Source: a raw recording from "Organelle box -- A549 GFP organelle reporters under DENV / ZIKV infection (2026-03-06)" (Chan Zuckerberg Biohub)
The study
Live A549 human lung adenocarcinoma cells, each well carrying one GFP-tagged organelle marker, were imaged in 3D every 6 h on a spinning-disk confocal in two uninfected wells, a Dengue-virus well and a Zika-virus well.

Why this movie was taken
It is one of many fields in a systematic collection of organelle reporters under infection, and was not chosen for what it shows. This field is from Dengue well C2 (9 fields, which may overlap and are not independent replicates). Left: GFP-tagged TOMM70 (mitochondrial outer membrane), a maximum projection that may not span the cells' whole depth, shown with gamma 0.7; the brightest parts can saturate. Right: label-free phase, one plane, reconstructed from brightfield. 0.353 µm per pixel. Four frames, at 0, 6, 12 and 18 h after the first; filming began a few hours after virus was added, exact delay and dose not given. No channel reports which cells are infected. Cells can move, divide or detach unseen between frames. No correction for bleaching, drift or focus. Contrast is fixed across the companion Dengue, Zika and uninfected movies.

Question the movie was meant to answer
Do the TOMM70-GFP signal, its distribution, or the cells' shape and number change over 18 h in a Dengue-exposed well, and if so how?

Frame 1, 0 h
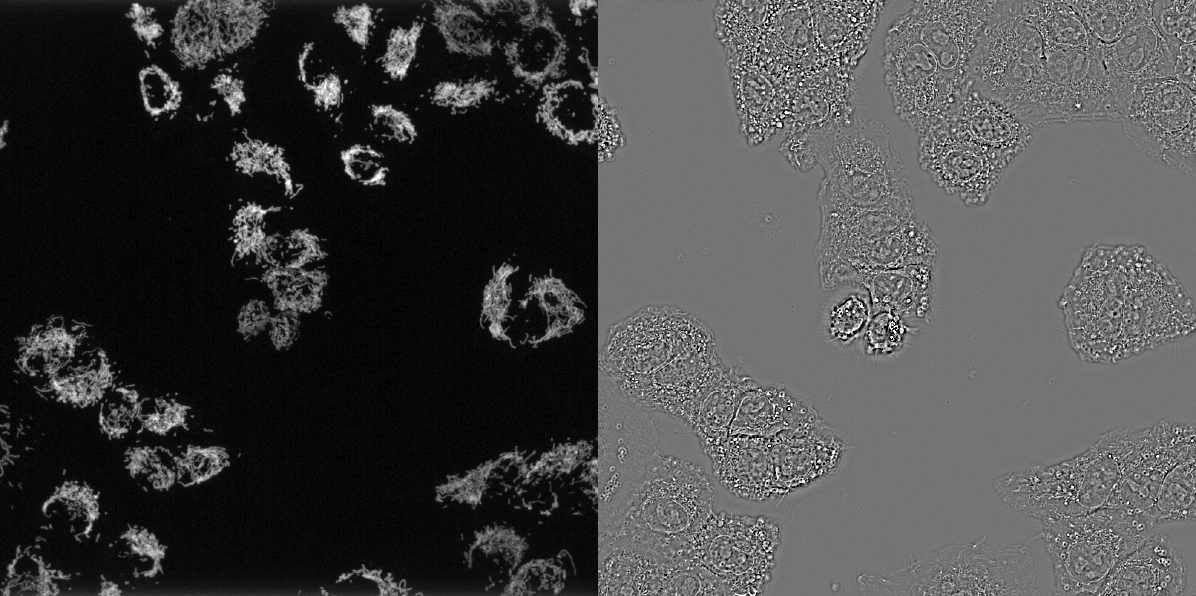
These A549 cells are lung epithelial cells growing as flat islands with bare substrate between them, and their mitochondria still form networks at this first time point. TOMM70 sits in the mitochondrial outer membrane and receives precursor proteins delivered by Hsp70 and Hsp90, so its GFP tag outlines the organelle but does not report membrane potential or respiration. Tubules normally fuse, divide and travel along microtubules. Here most cells hold threads mixed with short rods in rings, crescents or one-sided clusters around the nucleus, while the phase view shows their cytoplasm spreading well beyond.

Dengue replicates on ER membranes that contact mitochondria. In other work its NS4B protein elongates mitochondria, whereas its protease cleaves mitofusins and favours fragmentation; TOM70 also helps MAVS relay antiviral signals. The experiment asks whether network shape, TOMM70 level or cell survival shifts.

At the tip of the central column, two small, rounded, phase-contrasty cells lie side by side with short mitochondria throughout. They are probably daughters of a recent division, though early rounding from stress is possible. Neighbours differ in brightness and compactness, but hours of exposure have already passed and no infection marker exists, so this frame is a reference, not an uninfected baseline.

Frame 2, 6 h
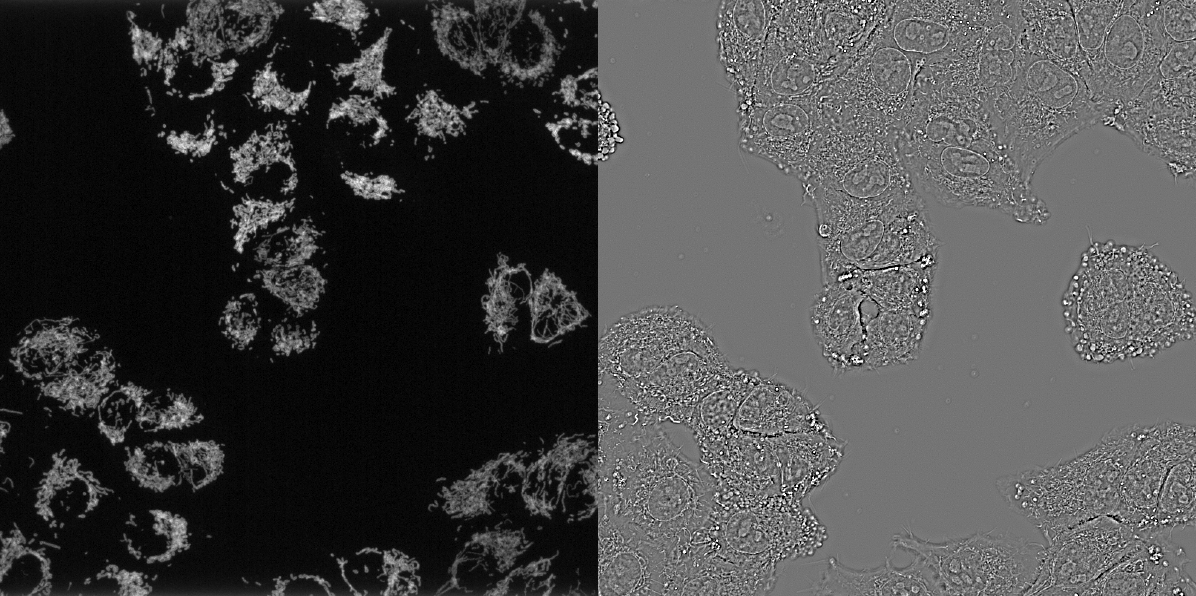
The epithelium is still growing and migrating: the two upper islands, separated by a cleft at 0 h, have spread into one sheet, and the lower-left islands have met, leaving only a small hole between them. Cell cover rises from about 56% to 63% of the field. The small rounded pair at the column tip has flattened and its mitochondria now sit more openly around the nuclei, which supports recent daughters re-spreading after division and weakens the stress reading.

As the cells flatten, the tight, bright mitochondrial clumps of the upper sheet loosen and spread out. One-sided caps were already present at 0 h and many persist, so they do not mark a new response. Broken-up networks are a local change: in the column, one or two bright cells show more free tubule ends and fewer threads than before, which suggests somewhat more fission there, although loosening also exposes ends that a dense clump hides. The rest of the sheet shows no consistent shift. The isolated pair at the right keeps long, thin threads in an open mesh. In A549 cells Dengue protease cleaves mitofusins and impairs fusion [PMC4696832], but cell cycle or crowding could explain one or two cells equally well. TOMM70 is about 9% dimmer where mitochondria lie while its summed signal does not fall, as expected if clumps thin out. No death is evident.

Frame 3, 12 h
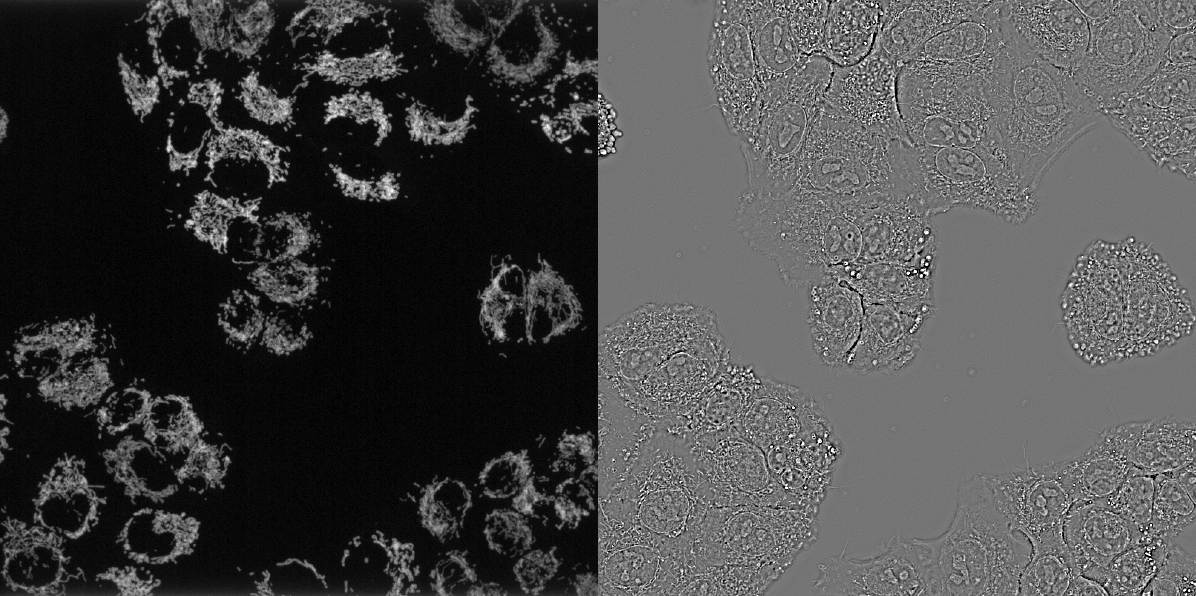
The epithelium keeps spreading and probably proliferating, with no visible cell death; cells now cover about 67% of the field. Beside the column, a cell pushes out a broad, thin lamella that has advanced nearly 30 µm since 6 h while most of its mitochondria stay near the nucleus. The hole between the lower-left islands and the gap between the tip cells have both closed into cell contacts. The lower-right island now shows roughly twice as many, smaller cells with compact mitochondrial rings where larger cells held long threads. Division of nearly every cell within 6 h would be fast for A549, so division probably combined with cells moving in from beyond the field edge. At the tip of the lower-left island, two small nuclei, about 8–9 µm across, now lie close together in what looks like one cell; this could be a binucleate cell or a faulty division.

Mitochondrial fragmentation is not progressing. The column cell that had gained free tubule ends at 6 h again has short, branched, connected tubules, so its fusion and fission have probably come back near balance. The tip pair keeps short rods, and the isolated pair keeps long threads, now arched around its nuclei. Nuclear-side caps and crescents persist, suggesting sustained microtubule-based positioning. TOMM70 shows no further loss. Nothing here separates a Dengue effect from division and migration.

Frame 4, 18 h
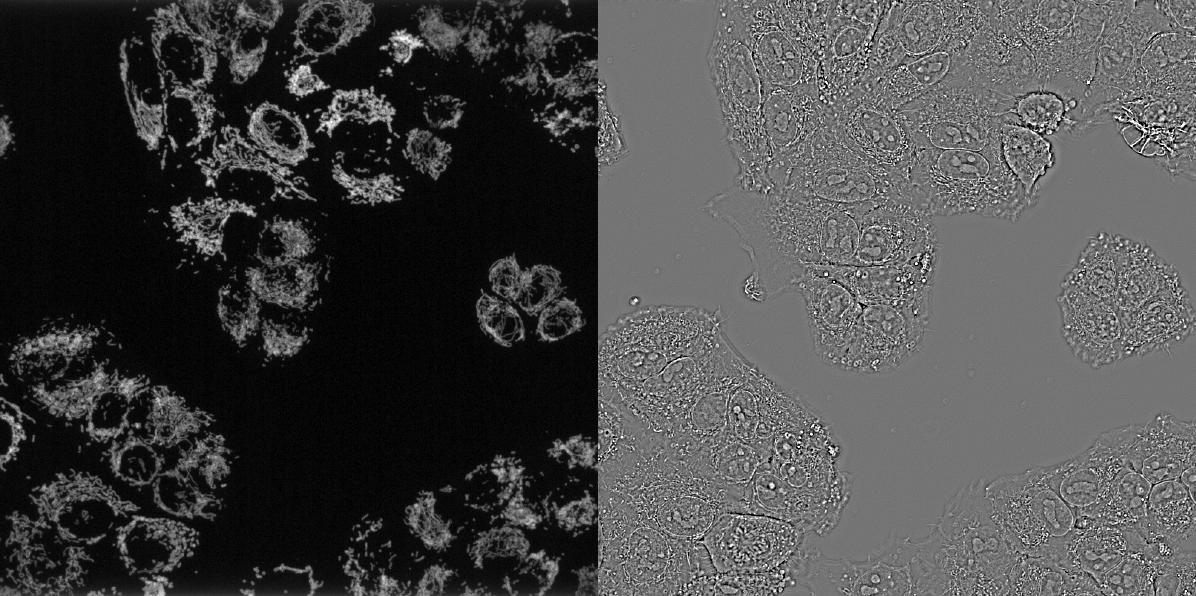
The cells are still proliferating late in the exposure. The isolated pair has become a tight group of four smaller cells within roughly the same footprint, each with its own ring of thread-like mitochondria, so both cells probably divided and shared out their networks. In the lower-left island another cell is entering mitosis: its nucleus has lost its nucleoli and smooth outline and is filled with short, thick condensed chromosomes, while the mitochondria around it, clumped at 12 h, now lie as separate short rods. Mitochondria are known to fragment in G2 as mitofusin 1 is degraded [PMC3542011], so these rods fit the cell cycle without needing a viral cause. At the upper sheet's edge, two small, phase-contrasty cells sit where one cell held a single mitochondrial crescent; they are probably daughters re-spreading, though retraction from stress is possible.

Farther right, a marginal cell has newly ballooned with clear compartments separated by thin strands, together about 15 µm across, and its mitochondria are short and clumped. Vacuolation or membrane blistering under stress is likely. Other fields of this Dengue well also show cells with large clear vacuoles at this time, and none was found in the uninfected fields compared, so a viral effect is plausible but unproven. No cell has clearly died.

Several upper-column cells hold longer, aligned tubules, including a nearly closed ring around a nucleus; stretching along the cell may align them as much as fusion does, and tip cells keep short rods. Beside the column, part of the lamella reaches about 12 µm farther while its lower edge retracts, still without mitochondria filling it. TOMM70 shows no uniform loss.

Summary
A549 epithelial cells maintain their mitochondria by balancing fusion and fission and by positioning them along microtubules; TOMM70-GFP marks the outer membrane, not respiration. At 0 h, separate islands held mixed threads and rods around their nuclei. By 6 h the two upper islands had joined, the lower-left islands had met, and a small rounded pair at the column tip had flattened, probably daughters re-spreading after division. Dense mitochondrial clumps loosened as cells spread, and one or two column cells had more broken tubules. By 12 h the clearest of these had connected tubules again, a column cell had pushed out a broad lamella, and the lower-right island contained more, smaller cells, probably through division and arrival from outside the field. By 18 h the isolated pair had become four smaller cells with thread-like rings, a lower-left cell was in prophase with condensed chromosomes and short mitochondrial rods, upper-column cells held longer, aligned tubules, and one marginal cell had swollen with large clear compartments. Networks differed between neighbours throughout. Cells kept spreading and dividing; no death was clear.

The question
The movie answers partly: it shows change, but not its cause. Cell cover rose from about 56% to 69% of the field and cell number increased. TOMM70-GFP brightness over mitochondria fell about 15%, mostly by 6 h, while its summed signal rose about 14%, so there was no net loss; smaller dimming at 6 h also occurs in uninfected fields. Mitochondrial shape showed no lasting field-wide fragmentation or elongation, only cell-by-cell differences. Comparison with three uninfected fields and two more Dengue fields shows overlapping growth and network shape. The exception is large clear vacuoles or blisters at 18 h, seen in single cells of all three Dengue fields and not found in the uninfected ones. All three come from one well and no infection marker exists, so even this is a lead, not an attribution.

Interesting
1. The isolated cells kept long threads for 18 h, apparently through division, while the tip pair kept rods. Lineage or local crowding may set the fusion–fission balance. Persistence is fairly clear, its cause uncertain. Test with lineage tracking at minutes-scale intervals, plus DRP1 and mitofusin staining.

2. A cell at the upper sheet's right margin developed clear compartments about 15 µm across in total between 12 and 18 h. They could be swollen ER or endosomal vacuoles or plasma-membrane blisters, from infection or other stress. Confidence is high that they appeared, low on identity and cause. Round granules or blebs along the isolated pair's margin are less informative, because uninfected islands carry them too. Test with ER, endosome and membrane dyes, NS3 staining, and counts of vacuolated cells across all wells.

3. A column cell's lamella appeared between 6 and 12 h, advancing nearly 30 µm, then reached about 12 µm farther by 18 h while its mitochondria stayed mostly near the nucleus. Protrusion may outpace mitochondrial transport, or need few mitochondria locally. The separation is clear in the projection, though thin, dim mitochondria could be missed. Test with microtubule imaging, local ATP sensors and Miro1 knockdown.

